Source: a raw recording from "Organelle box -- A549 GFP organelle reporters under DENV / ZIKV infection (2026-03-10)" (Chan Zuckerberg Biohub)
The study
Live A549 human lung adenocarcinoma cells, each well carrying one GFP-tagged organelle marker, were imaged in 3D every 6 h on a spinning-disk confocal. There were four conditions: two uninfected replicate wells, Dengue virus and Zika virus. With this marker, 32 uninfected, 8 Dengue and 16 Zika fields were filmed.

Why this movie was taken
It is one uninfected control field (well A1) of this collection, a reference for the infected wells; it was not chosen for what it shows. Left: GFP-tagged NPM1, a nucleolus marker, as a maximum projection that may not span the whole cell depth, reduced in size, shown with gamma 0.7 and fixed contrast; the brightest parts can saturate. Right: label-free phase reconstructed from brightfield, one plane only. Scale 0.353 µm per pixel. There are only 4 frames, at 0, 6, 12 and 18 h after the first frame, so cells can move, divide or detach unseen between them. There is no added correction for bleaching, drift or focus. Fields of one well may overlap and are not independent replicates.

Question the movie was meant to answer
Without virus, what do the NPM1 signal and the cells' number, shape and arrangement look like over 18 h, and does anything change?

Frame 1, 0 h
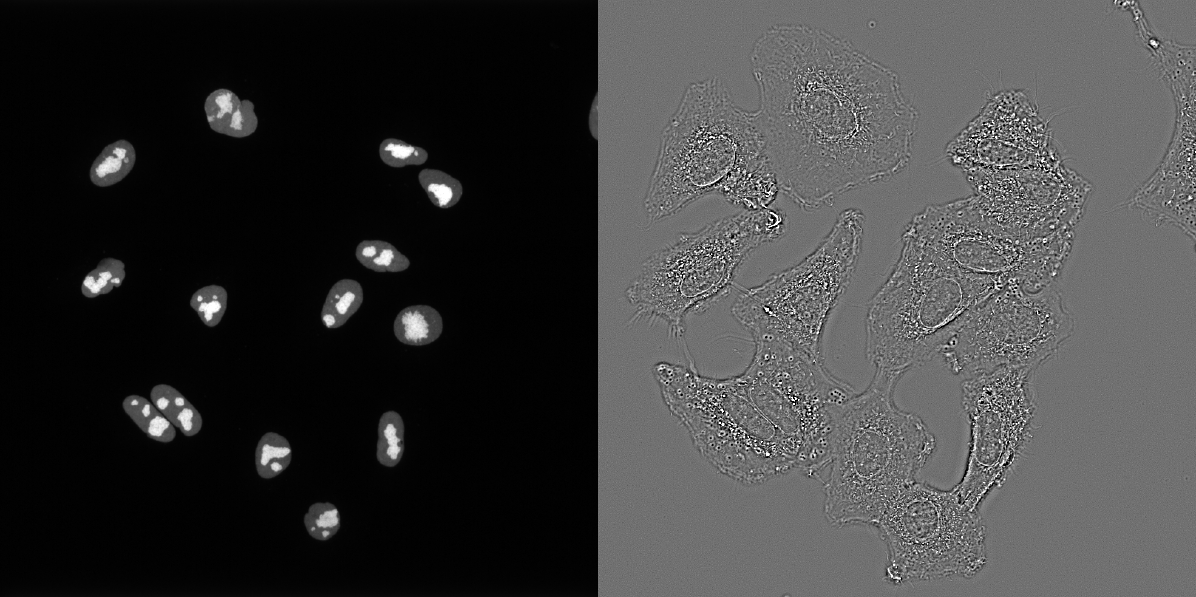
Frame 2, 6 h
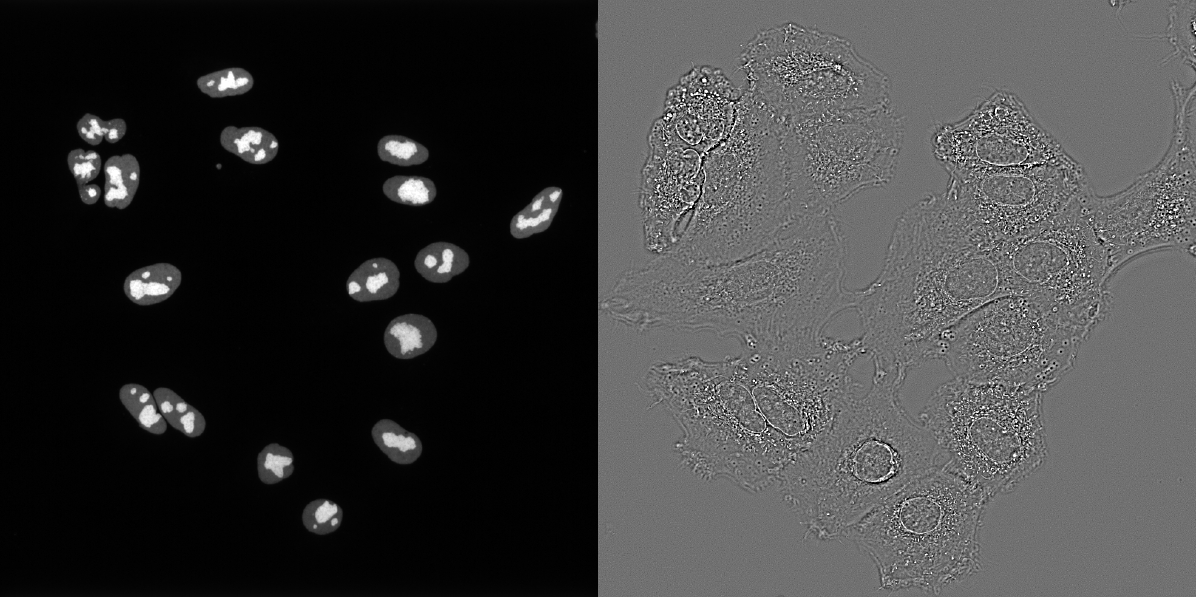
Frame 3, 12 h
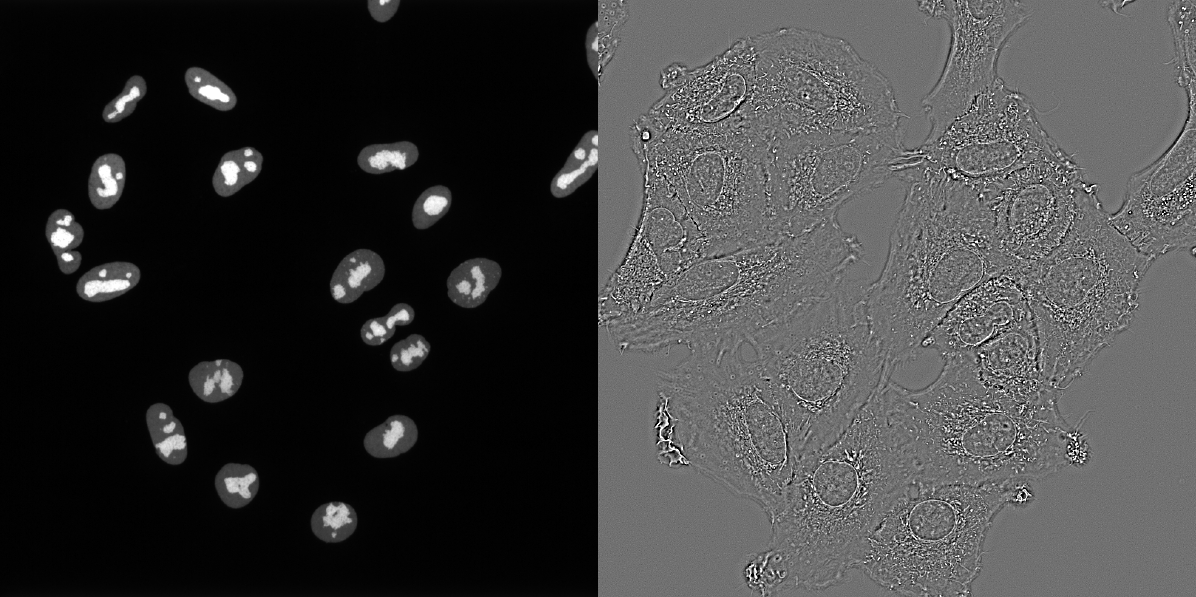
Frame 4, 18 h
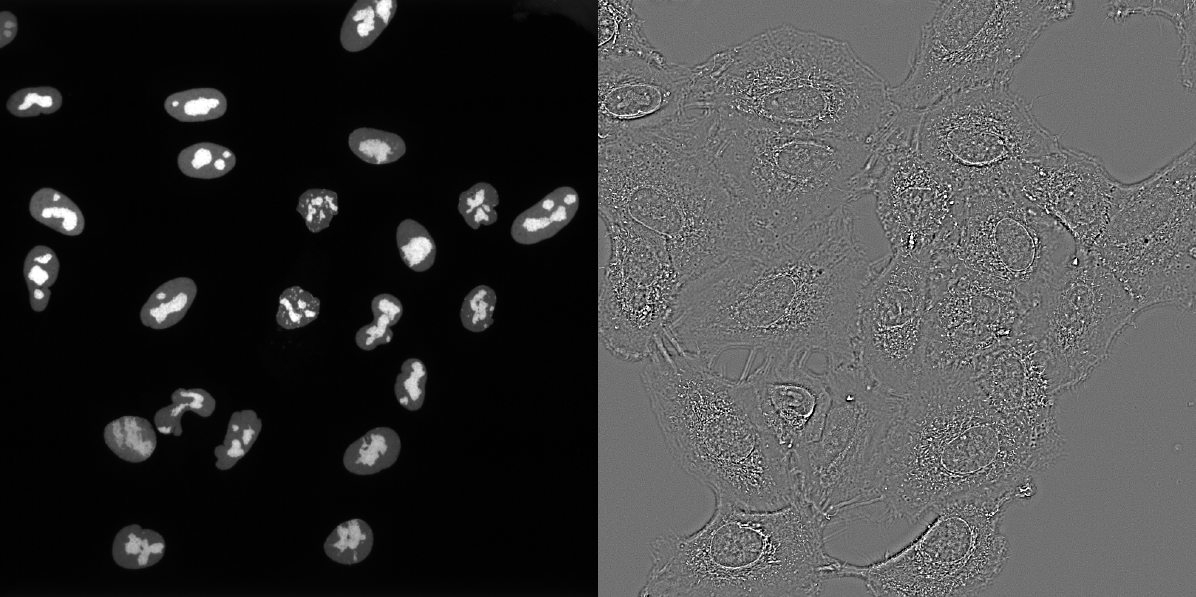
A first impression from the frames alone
Two nuclei at the same stage of nucleolar rebuilding, with cytoplasmic NPM1 specks in only one. At 18 h both nuclei hold many NPM1 specks beside larger patches, and only one interphase nucleus with two nucleoli lay here at 12 h. Their matched state and small size fit early G1 sisters. Known work places NPM1 in prenucleolar bodies and in cytoplasmic nucleolus-derived foci after mitosis. The unexplained part is the asymmetry: haze and cytoplasmic specks appear around one nucleus only. Unequal partition of foci or unequal re-import is a guess, and projection depth could also hide specks in the other cell.

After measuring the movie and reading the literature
Stray nucleolar protein in one likely sister cell
Two neighbouring nuclei are rebuilding their nucleoli, apparently just after division, and only one of the two cells shows a faint glow and about five dots of the nucleolar protein NPM1 outside its nucleus; this exact pairing of glow and dots was not clearly repeated in eight other likely sister pairs.

What could not be tested comes first. The division was not filmed, and there is no DNA dye, second nucleolar marker or full stack. Sisterhood, the nature of the dots and the mechanism are inferred.

What is seen: at 18 h two small crinkled nuclei, about 100 pixels (36 µm) apart, hold larger NPM1 patches with many fine specks. This fits nucleoli being rebuilt from prenucleolar bodies after mitosis (PMC3347620; PMC10022746). At 12 h one large nucleus, the largest in its frame, lay near their midpoint and has no other obvious heir.

The asymmetry is in the pixels. Cytoplasm beside the lower nucleus averages 3.7-4.1 grey levels, against 2.6-3.1 beside the upper and 1.7 in a cell-free gap. The upper cell's glow falls with distance as around other nuclei without haze; the lower stays higher. More than 6 pixels from the nucleus the lower cell has 5 dots, four clear, and the upper none. The signal is tiny, about 2% of full scale for the dots and 0.1% for the haze. Against it, near the nucleus the lower cell's haze is matched by interphase halo, and its strongest sector ranks only 21st of 222. A maximum projection that misses part of the depth could hide dots in the upper cell. Gamma and saturation also limit comparison of nuclear brightness.

It does not clearly repeat. Haze and clear dots in the same one cell appear in 1 of 9 likely pairs measured. Haze alone is clearly unequal in one Dengue-well pair (3.42 v 1.05) and weakly in two uninfected pairs. In uninfected2_12 both cells are hazy, and the clear dots lie in the cell with lower median haze. My earlier speck counts for that pair and the Dengue pair were mostly weak texture and are withdrawn as repeats. Interphase cells at 0 h also have some dots.

The best reading is early G1 sisters differing modestly in leftover mitotic NPM1. Slow re-import predicts a dimmer hazy nucleus, yet it is about 21% brighter here and also brighter in the Dengue pair; it is dimmer in uninfected2_7 and equal in uninfected1_9. This does not decide between partition and import. Nuclear leak and autofluorescent granules remain possible.

Cytoplasmic NPM1 foci lasting to telophase and G1 are established. What remains new is one likely A549 pair that differs. The record has no paper, and two possibly relevant papers could not be opened. Imaging every few minutes through mitosis with full stacks, summing NPM1 per daughter, would separate the explanations.

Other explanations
These are overlapping mechanisms or partial alternatives, so the figures do not sum to 100%.

1. Unequal partition of NPM1 (about 25%). For: the lower nucleus is also brighter (451 v 373 projected units), as in DENV_7 (431 v 361). Against: the reverse in uninfected2_7 (174 v 256), about equal in uninfected1_9 (319 v 330); uninfected2_12 (398 v 342) is uncertain because its nuclei touch and its haze ranking changes with the statistic.

2. Slower re-import or slightly later rebuilding in one daughter (about 25%). For: more nuclear specks and residual haze in the lower cell. Against: its nuclear signal is higher, though projection and saturation weaken this. Rivals 1 and 2 are versions of the best explanation and cannot be separated with 6 h frames.

3. Nuclear envelope leak (about 8%). For: diffuse haze, crinkled outline. Against: the equally crinkled neighbour shows none. No leak marker exists here.

4. Specks are autofluorescent granules or debris (about 20% for the specks alone). For: they lie in phase-granular perinuclear cytoplasm; interphase cells at 0 h hold up to 4 dots here and up to 6 in uninfected1_9; dots and haze dissociate in uninfected2_12. Against: at 18 h no other nucleus in this field has more than 1.

5. Upper-cell signal hidden outside the projection (about 10%). Cannot be tested; haze far from the nucleus in only one cell argues against it for the diffuse part.

6. Not sisters (about 15%). Another young-looking pair lies nearby, but a second large 12 h nucleus at (473,282) accounts for it.

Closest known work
PMC3347620 (opened, passages), the nearest: mouse NIH/3T3, FISH. It states that nucleolus-derived foci of 0.2-2 µm containing B23/NPM1 form in the cytoplasm after chromosome separation, that late foci are seen in late telophase and G1, and that prenucleolar bodies form in daughter nuclei. Same: structures and stage. Different: mouse, fixed, pre-rRNA; passages read do not compare sisters.

PMC10022746 (opened, passages): human cells. It summarises chromosome periphery, then diffuse cytoplasm and cytoplasmic foci, then prenucleolar bodies in early G1, and counts nucleolin foci with and without CCDC86. Same: haze and foci as normal mitotic-exit states. Different: no sister comparison in passages read, no A549 NPM1.

What is left as new: only one example of a haze-and-dots difference within a likely A549 sister pair.

PMC1750924 (abstract only): aggresomes inherited by one daughter, an analogy. PMC8491657 (abstract only): unequal sibling nuclei in fly neuroblasts, a different kind of division.

Two papers on postmitotic nucleolar reassembly and cytoplasmic foci, recalled from memory, could not be opened and may already contain sister comparisons.

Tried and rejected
- My first draft treated 8 v 1 specks in uninfected2_12 and 16 v 1 in DENV_7 as repeats. The recheck withdraws this. The 8 in uninfected2_12 are weak texture near threshold (contrast 2.2-2.6), while the two clear dots (13.3 and 6.0) are in the other cell, at the field edge. In DENV_7 one dot is clear (5.0); the others listed are weak (2.6-3.0), some on outer structures.
- uninfected2_12 haze ranking depends on the statistic: median 5.57 v 4.25, 90th percentile 7.39 v 7.91. Not counted as clear inequality.
- Whole-ring haze averages: dominated by nuclear halo; replaced by patches and distance profiles.
- A speck threshold of 1.4 gave hundreds of negative peaks, so counts use 2.0 and above.
- Dots around the smaller uninfected2_7 frame 3 cell look like surface blebs in phase; not counted as foci.
- ZIKV_11 frame 1 was badly segmented; numbers not used.
- Focus or saturation change as the cause: rejected.

